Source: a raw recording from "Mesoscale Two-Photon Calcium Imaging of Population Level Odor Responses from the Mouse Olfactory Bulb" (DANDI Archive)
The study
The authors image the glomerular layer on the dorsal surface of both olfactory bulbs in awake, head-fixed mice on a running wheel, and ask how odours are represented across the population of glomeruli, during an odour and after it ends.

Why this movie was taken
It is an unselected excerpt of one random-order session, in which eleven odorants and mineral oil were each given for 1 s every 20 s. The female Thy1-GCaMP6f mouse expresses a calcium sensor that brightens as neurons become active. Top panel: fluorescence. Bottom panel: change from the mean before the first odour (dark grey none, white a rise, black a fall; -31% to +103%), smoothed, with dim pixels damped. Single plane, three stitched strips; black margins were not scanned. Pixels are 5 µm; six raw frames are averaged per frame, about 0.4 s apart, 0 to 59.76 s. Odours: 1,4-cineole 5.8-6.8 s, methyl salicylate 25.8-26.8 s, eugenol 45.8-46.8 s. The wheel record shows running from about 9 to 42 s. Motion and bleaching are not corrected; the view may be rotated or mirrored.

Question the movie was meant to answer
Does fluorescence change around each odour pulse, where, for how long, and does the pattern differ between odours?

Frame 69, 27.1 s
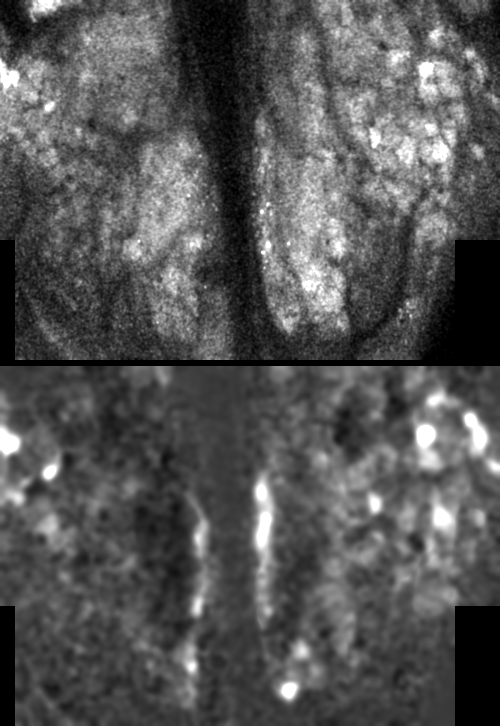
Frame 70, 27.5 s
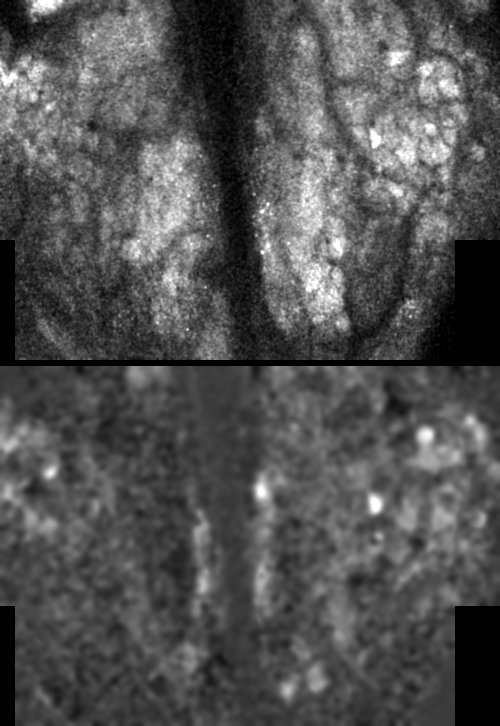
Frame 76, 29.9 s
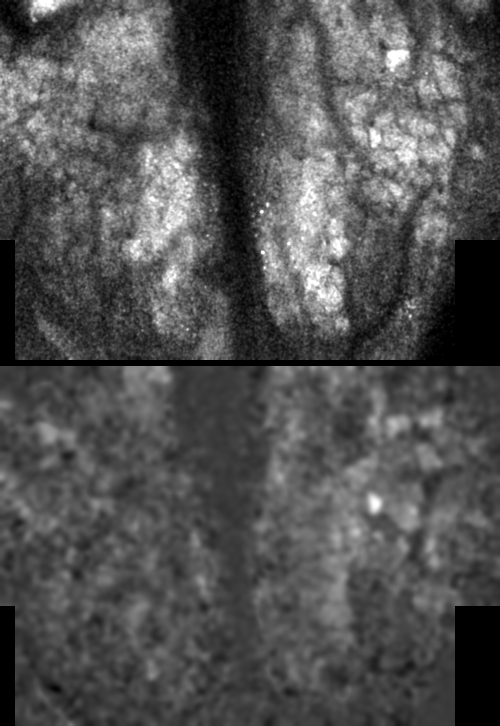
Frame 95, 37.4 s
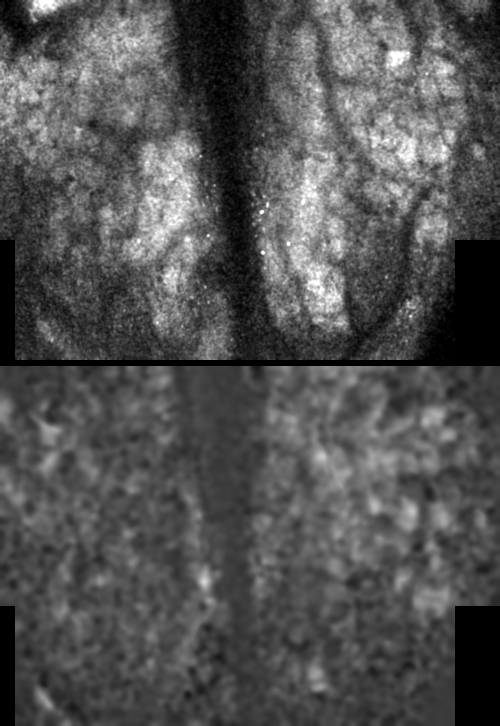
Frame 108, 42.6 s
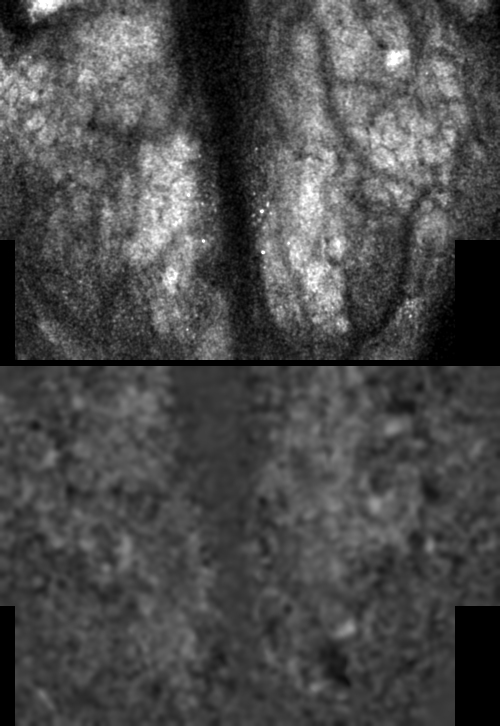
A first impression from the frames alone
The same glomerulus switches off fast after one odour and stays on for many seconds after another. Seen: the lateral neighbour is strongly recruited late by methyl salicylate (26.7-27.1 s) and is back near its pre-odour running level at 27.5 s. The same site stays at roughly double its resting fluorescence for about six seconds after eugenol, apart from one dip. During methyl salicylate a different glomerulus is the one that persists. Inference: persistence is not a fixed property of a glomerulus (a slow sensor, high excitability or weak inhibition). It depends on the odour-glomerulus pair, so the set of still-active glomeruli could carry odour identity after the pulse. Receptor affinity for lingering odour is the simplest explanation. Odour-dependent recruitment of inhibition is another: methyl salicylate drives many more glomeruli, which could truncate this one. Running during methyl salicylate and rest during eugenol is a confound.

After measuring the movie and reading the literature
One glomerulus outlasts one odour, not another
In one mouse, a single smell-input spot flashed for about a second after methyl salicylate but glowed for seven to eight seconds after eugenol; eugenol drove it roughly five times harder and came at rest instead of during running, so one trial of each cannot say that the odour itself set the duration.

The tests that would show odour-specific persistence cannot be run here: there are no repeats, no matched running state, no matched input strength and no sniff or nasal odour record. The contrast occurs at one of nine sites answering both odours, and I found no clear case in four other movies.

At that one site the observation is sound. A lateral glomerulus rises late with methyl salicylate, from 149% to 211% of resting brightness, and is back at 152% in the next second. After eugenol it exceeds the display and then holds near 196% for some six seconds, apart from one dip, falling at about 54 s. In-plane movement is at most half a pixel. The methyl salicylate response exceeds all 72 other running windows, so it is probably evoked. The sensor is not simply slow, because bursts at the same site vanish within one or two frames. Averaging and clipping cannot create the hold; depth movement is not excluded.

Why it differs is unknown. Eugenol drove the site about five times harder, and a strong ligand lingering in the nose would outlast a weak one. I think this most likely, at about 50%. A spot in a similar position in the other bulb supports it: its longer eugenol tail is in proportion to its peak, late/peak 0.13 against 0.15 after methyl salicylate. It therefore does not repeat the odour-specific contrast. Against simple scaling, other strongly driven sites lost their signal quickly, the late methyl salicylate signal was lower than predicted, and durations still differ when output level is matched.

Running is the next rival. Methyl salicylate came while the mouse ran, and its fall looks like the fall of five bursts with no odour present at the time. Yet another glomerulus stayed bright for ten seconds in that same trial. The active area may also differ: at the rim, methyl salicylate resembles the early eugenol pattern, unlike the bursts, although with the core included this difference disappears. Covariation between the bulbs is similar in all periods and decides nothing.

So the first reader's sighting is right, and a fixed slow sensor is ruled out for this site. The odour-glomerulus rule is untested. The nearest paper already reports that one glomerulus has different time courses for different odorants, including slow returns after offset, in both input and calcium output. The source paper reports odour-specific activity decodable for 10-15 s after such pulses. What is left is a single unreplicated example.

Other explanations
Running and sniffing state (about 22%). For: MS came in running, eugenol at rest; the MS fall matches burst falls at the same site (5 of 5); the baseline was +45%, SD 19, so a small tail could be hidden. Against: another glomerulus held for about 10 s in that same running trial.
Different compartments or an overlapping neighbour (about 15%). For: rim pattern of MS resembles the early eugenol pattern, unlike five bursts; the right edge has a lower eugenol late/peak, 0.33. Against: the core also rose to +105% with MS and fell to +52% next frame; with the core included MS matches the held map as well as bursts do (0.75).
Odour-dependent inhibition or other circuit gating specific to the pairing (about 8%). For: late MS signal below the amplitude-scaled prediction. Against: only 1 of 9 sites; the MS hold-out is not truncated; nothing measures inhibition.
Artefact (about 5%). Motion in the plane, slow sensor and background excluded as main cause; depth movement during running is not excluded in a single plane.

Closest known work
Nearest: PMC8059884 (opened). Mouse bulb glutamate imaging on mitral/tufted tufts: response patterns, including prolonged increases that return slowly after offset, varied for the same glomerulus across odorants; in awake mice too, glutamate and calcium time courses matched (r 0.90), and concentration changed the dynamics. Same: odorant-dependent time course within a glomerulus, already visible in the input. Differs: 2-4 s odours, replicates, no 6-8 s hold singled out. Left as new: only one example, after a 1 s pulse, of a 6-8 s hold, unreplicated.
PMC3240484 (opened): cites Spors 2006 for odour- and glomerulus-specific input durations; Spors itself, PMC6674558, not readable.
PMC3610170 (opened): awake glomerular signals need knowledge of sniffing to be interpreted; supports the running/sniffing rival.
PMC6768483 (opened): responses after odour removal in the bulb, concentration dependent; off-type, not holds.
PMC13066794 (opened): source paper, population decoding.

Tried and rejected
Could not be run: repeat trials of both odours in this mouse, rest against running, matched concentration, sniff record, nasal odour, axon imaging. These are the tests the pairing claim needs.
Came out against the claim: counts (1 of 9 sites, 0 clear in 4 movies); left site shows no difference in late/peak ratio (0.15, 0.13); MS fall equals odour-independent burst falls; mouse 1716 spots hold after both odours. My first reading, that the left site repeats the contrast and that left-right covariation marks shared input, is withdrawn.
Rejected: in-plane motion (at most 0.5 px); background brightness (local subtraction keeps it); fixed slow sensor (bursts fall in 1-2 frames); MS as a chance running burst (0 of 72 windows as large). Data handling: averaging to 0.4 s cannot make a 6 s hold, but limits the MS fall to about one frame; display clipping hides the eugenol peak, not its duration; single-plane imaging leaves depth movement open; an excerpt with one trial per odour can make a chance difference look like a rule.

